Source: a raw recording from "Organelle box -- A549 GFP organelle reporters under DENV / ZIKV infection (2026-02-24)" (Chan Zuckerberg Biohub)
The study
Live human lung adenocarcinoma cells (A549), each well carrying one GFP-tagged organelle marker, were imaged every 6 h on a spinning-disk confocal in two uninfected wells, a dengue-virus well and a Zika-virus well. The collection allows organelles and cell shape to be compared between conditions.

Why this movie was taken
It is one uninfected control field from well A1, one of 18 uninfected fields with this marker (wells A1 and B1). Left: GFP-tagged MAP4, a marker for microtubules, as a maximum projection that may not span the whole cell depth, shown with gamma 0.7; the brightest parts can saturate. Right: label-free phase of the same field, one plane, reconstructed from brightfield. There are only 4 frames, at 0, 6, 12 and 18 h after the first; filming began a few hours after virus was added to the infected wells. Scale 0.352 µm per pixel, so each panel is about 210 µm wide. Cells can move, divide or detach unseen between frames. Bleaching, drift and focus are not corrected. Fields of one well may overlap and are not independent replicates. Nobody chose this field for what it shows.

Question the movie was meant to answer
Without added virus, how do the MAP4 pattern, cell shape, cell number and cell positions compare across the four time points?

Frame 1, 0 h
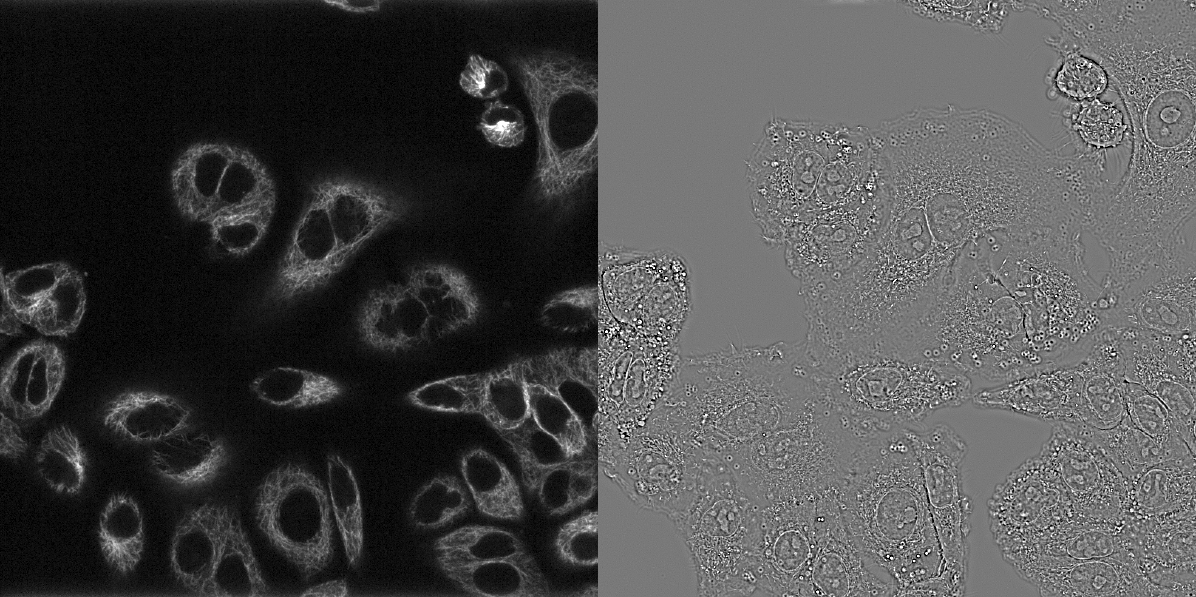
These A549 cells, an epithelial line from a human lung tumour, carry GFP-tagged MAP4, which binds along microtubules and, from other work, stabilises them. Microtubules form tracks for organelle transport, help maintain cell shape and are rebuilt into a spindle at mitosis, when MAP4 phosphorylation weakens its binding [PMC12830715]. Without added virus, this field will show how far growth, movement and division alone alter the network over 18 h.

Most cells are now in interphase: MAP4 marks dense filament meshes around dark nuclei, often heavier on one side. The cells form spread islands beside open substrate. Phase shows the cell at the upper free edge extending a broad, thin lamella well beyond its MAP4 signal, perhaps because the projection misses the lowest layer or the filaments there are too sparse to detect.

Two small, round neighbours near the upper right concentrate MAP4 in bright bundles next to dark, probably nuclear areas. They are probably daughters just finishing division, though rounding for another reason is possible. Several paired nuclei lie a thin MAP4-lined strip apart, so they could be binucleate cells or tightly apposed cells. In the centre, two MAP4 meshes meet along a sharp phase border, so these are probably two adjoining cells. One of them has several dark compartments crossed by filaments, suggesting a lobed nucleus, several nuclei, or vacuoles.

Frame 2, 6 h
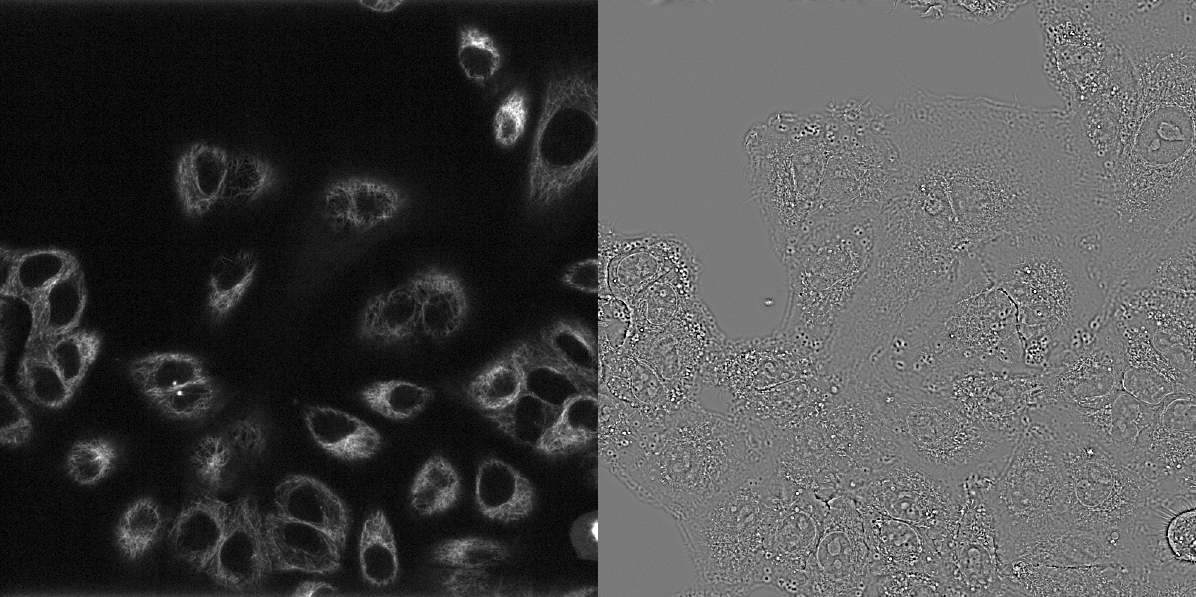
The cells keep growing, spreading and dividing, while most retain a MAP4 mesh around the nucleus. The two small round neighbours have flattened and now have perinuclear meshes, which supports the view that they were daughters returning to interphase. Near the left island, a closely apposed pair has two bright MAP4 spots about 4 µm apart, one on each side of their shared boundary. They may be the two halves of a midbody, the microtubule bundle left by cytokinesis, although MAP4 aggregates are possible. A newly rounded cell at the lower right edge has a compact bright MAP4 focus over a diffuse haze, probably a mitotic spindle with some MAP4 released, but the field cuts it off.

Phase shows spreading cells filling the open wedge at lower right and narrowing the gap to the left island. At the upper free edge, the close pair of nuclei is resolving into two MAP4 meshes, one bright and one faint, which favours two apposed cells over one binucleate cell. The two central cells stay joined along their sharp phase border.

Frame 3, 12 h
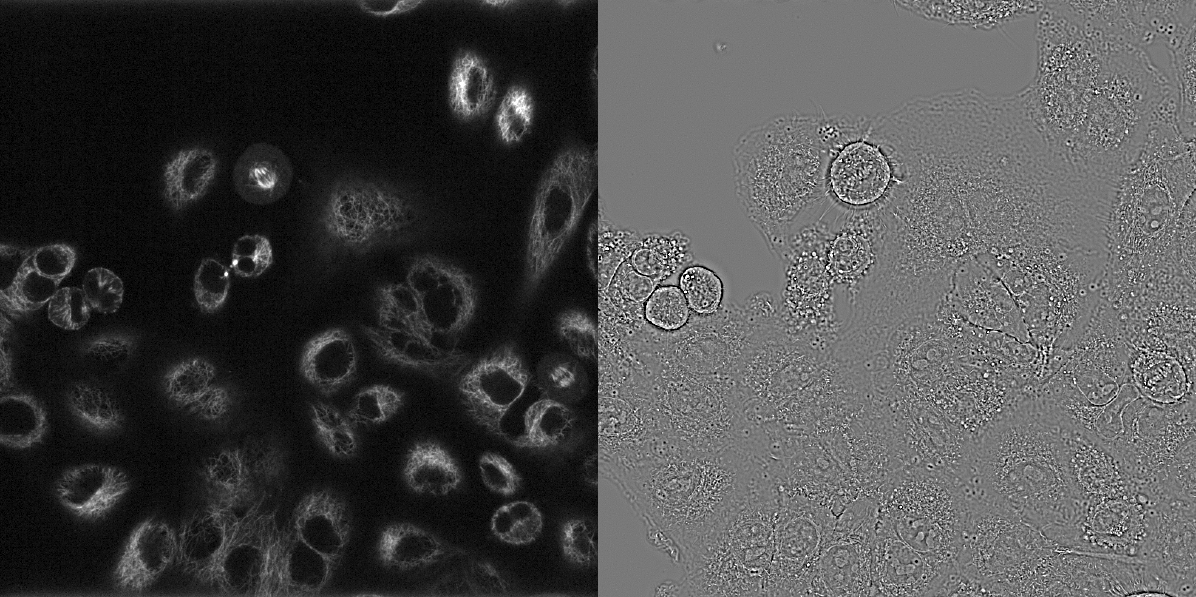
Division now stands out in this field, with cells caught at different stages. Two rounded cells, one beside the upper free edge and one within the right-hand group, have lost their interphase mesh: MAP4 forms paired bright bands, probably half-spindles flanking unlabelled chromosomes, within a diffuse haze that fits release of some MAP4 from microtubules. Thin phase-visible fibres still tie the upper cell to the substrate. It sits where one of the close pair of nuclei lay, and its partner remains in interphase, so that pair was probably two separate cells. Phase shows a third rounded cell with similar fibres, almost entirely cut off by the lower edge.

At the left island, two touching round cells have MAP4 filaments radiating into their cytoplasm, probably daughters rebuilding interphase arrays. Further right, two small cells meet at two bright MAP4 spots about 5 µm apart, probably midbody arms. They occupy the site of one earlier cell, its likely mother; one has two dark compartments, perhaps a lobed nucleus. The earlier spotted pair, probably the apposed cells still nearby, has lost its spots, consistent with completed separation.

Neighbours have also closed most of the lower part of the gap beside the left island. Near the bright daughters, the cell with the very large nucleus has given way to a narrower cell whose nucleus is less than half that area, perhaps a daughter or a cell that moved in.

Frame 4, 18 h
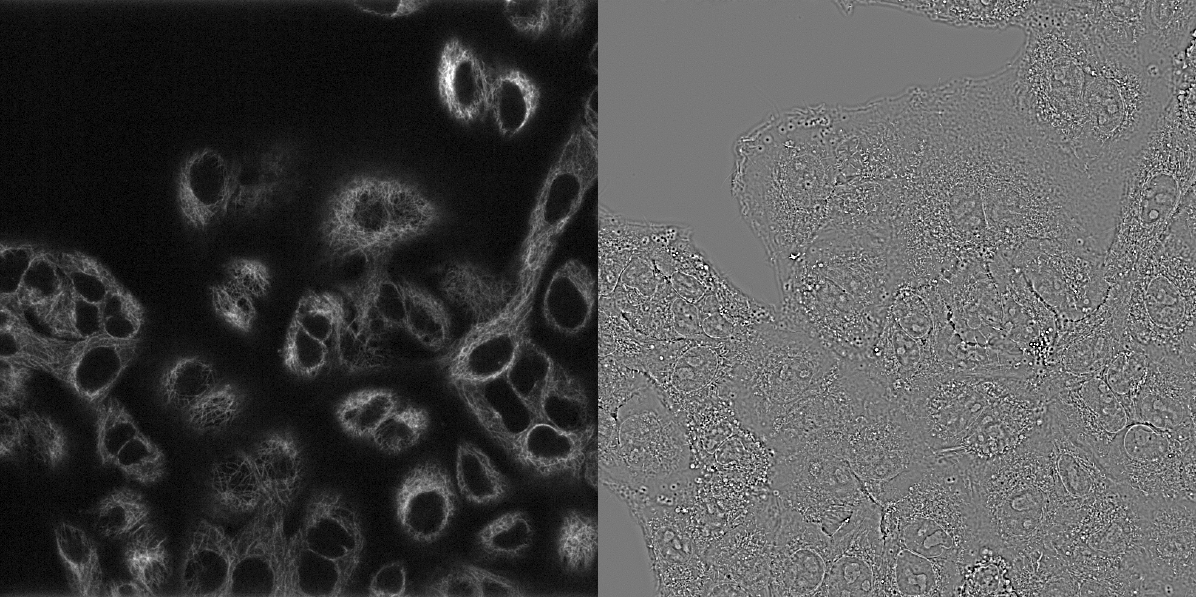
The dividing cells seen 6 h ago have re-entered interphase: no cell now shows a clear spindle, and MAP4 again marks meshes around dark nuclei. In the right-hand group, the spindle is gone and more nuclei lie between thin MAP4-lined strips, consistent with division followed by spreading, although migration could add cells. The rounded cell at the upper free edge has also disappeared; two faint new MAP4 meshes lie on either side of a new phase border there, so both daughters have probably flattened, and the spread layer again covers the ground its retraction fibres had crossed.

The two round daughters at the left island have probably flattened into its enlarged, crowded edge. The midbody-like spots are gone, with two small meshes close by, so that pair has probably separated.

Along the right side, long parallel microtubules now run through a narrow cell extension to this group, probably reflecting elongation between neighbours. Across these four uninfected time points, division and spreading change the network's shape locally, without a lasting field-wide loss of MAP4 filaments.

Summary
MAP4 binds microtubules, so it shows A549 cells alternating between an interphase network that supports shape and transport and a mitotic spindle that separates chromosomes. At 0 h most cells had perinuclear meshes, while two small round neighbours had bright bundles; by 6 h these had flattened, as newly divided daughters would. Also at 6 h, a cell at the lower right edge had rounded around a compact MAP4 focus, and a pair near the left island had midbody-like spots about 4 µm apart. At 12 h two rounded cells had spindle-like paired bands in a diffuse haze, probably MAP4 released from microtubules. One of them had been half of a close pair at the upper free edge. Two round, touching cells had radiating filaments, and another pair was joined by two bright spots. By 18 h no clear spindles or midbody-like spots remained, and meshes occupied most of those sites, including two faint ones where the upper cell had rounded. Meanwhile the cells filled the lower right wedge by 6 h and closed most of the lower part of the gap beside the left island by 12 h, probably by spreading, migration and division together.

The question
Partly answered. All four frames show that interphase cells keep a filamentous, perinuclear MAP4 mesh; rounding cells replace it temporarily, most clearly at 12 h, and meshes return at those sites by 18 h. Cells flatten, crowd or elongate, and the islands merge: open substrate falls from about a quarter of the field to about a sixth, mostly left at the top. MAP4-labelled nuclei or cell bodies, counted by eye and including those cut by the edges, rise from roughly 40 at 0 h to 44, 51 and about 60 at 18 h. These are estimates, because nuclei overlap, some cells may be multinucleate and cells cross the field edges, so division and immigration both contribute. Six-hour gaps make many lineages and paths uncertain. One field cannot represent all uninfected wells or show what a virus would change.

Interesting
First, the cell at the upper free edge keeps a broad lamella with little detectable MAP4 from 0 to 18 h. The lamella is clear, but its microtubule content is not: filaments may be sparse, MAP4-poor or below the projection. Tubulin staining with full-depth stacks would distinguish these.

Second, beside the bright daughters a broad cell with a very large nucleus (about 280 to 300 µm² at 0 and 6 h) is replaced by an elongated cell with a nucleus of about 120 to 130 µm² at 12 and 18 h, which has several nucleoli instead of one dominant one. A single cell narrowing is therefore unlikely; the elongated cell may be a daughter born unseen between 6 and 12 h, or a neighbour that moved in. Its long parallel microtubules at 18 h could reflect crowding or directed migration. Imaging every few minutes would settle its origin, and brief nocodazole treatment would test whether microtubules are needed for the elongation.

Third, several cells contain multiple dark compartments, including a small round one low on the right at 12 h and one of the two cells joined by midbody-like spots. Lobed nuclei, several nuclei after faulty division, or vacuoles are possible; confidence is low. Close paired nuclei are also not all alike: the upper pair behaved as two cells, while the two nuclei of the lamella-bearing cell stayed side by side throughout and could belong to one binucleate cell. DNA, lamin and membrane labels with lineage tracking would decide.

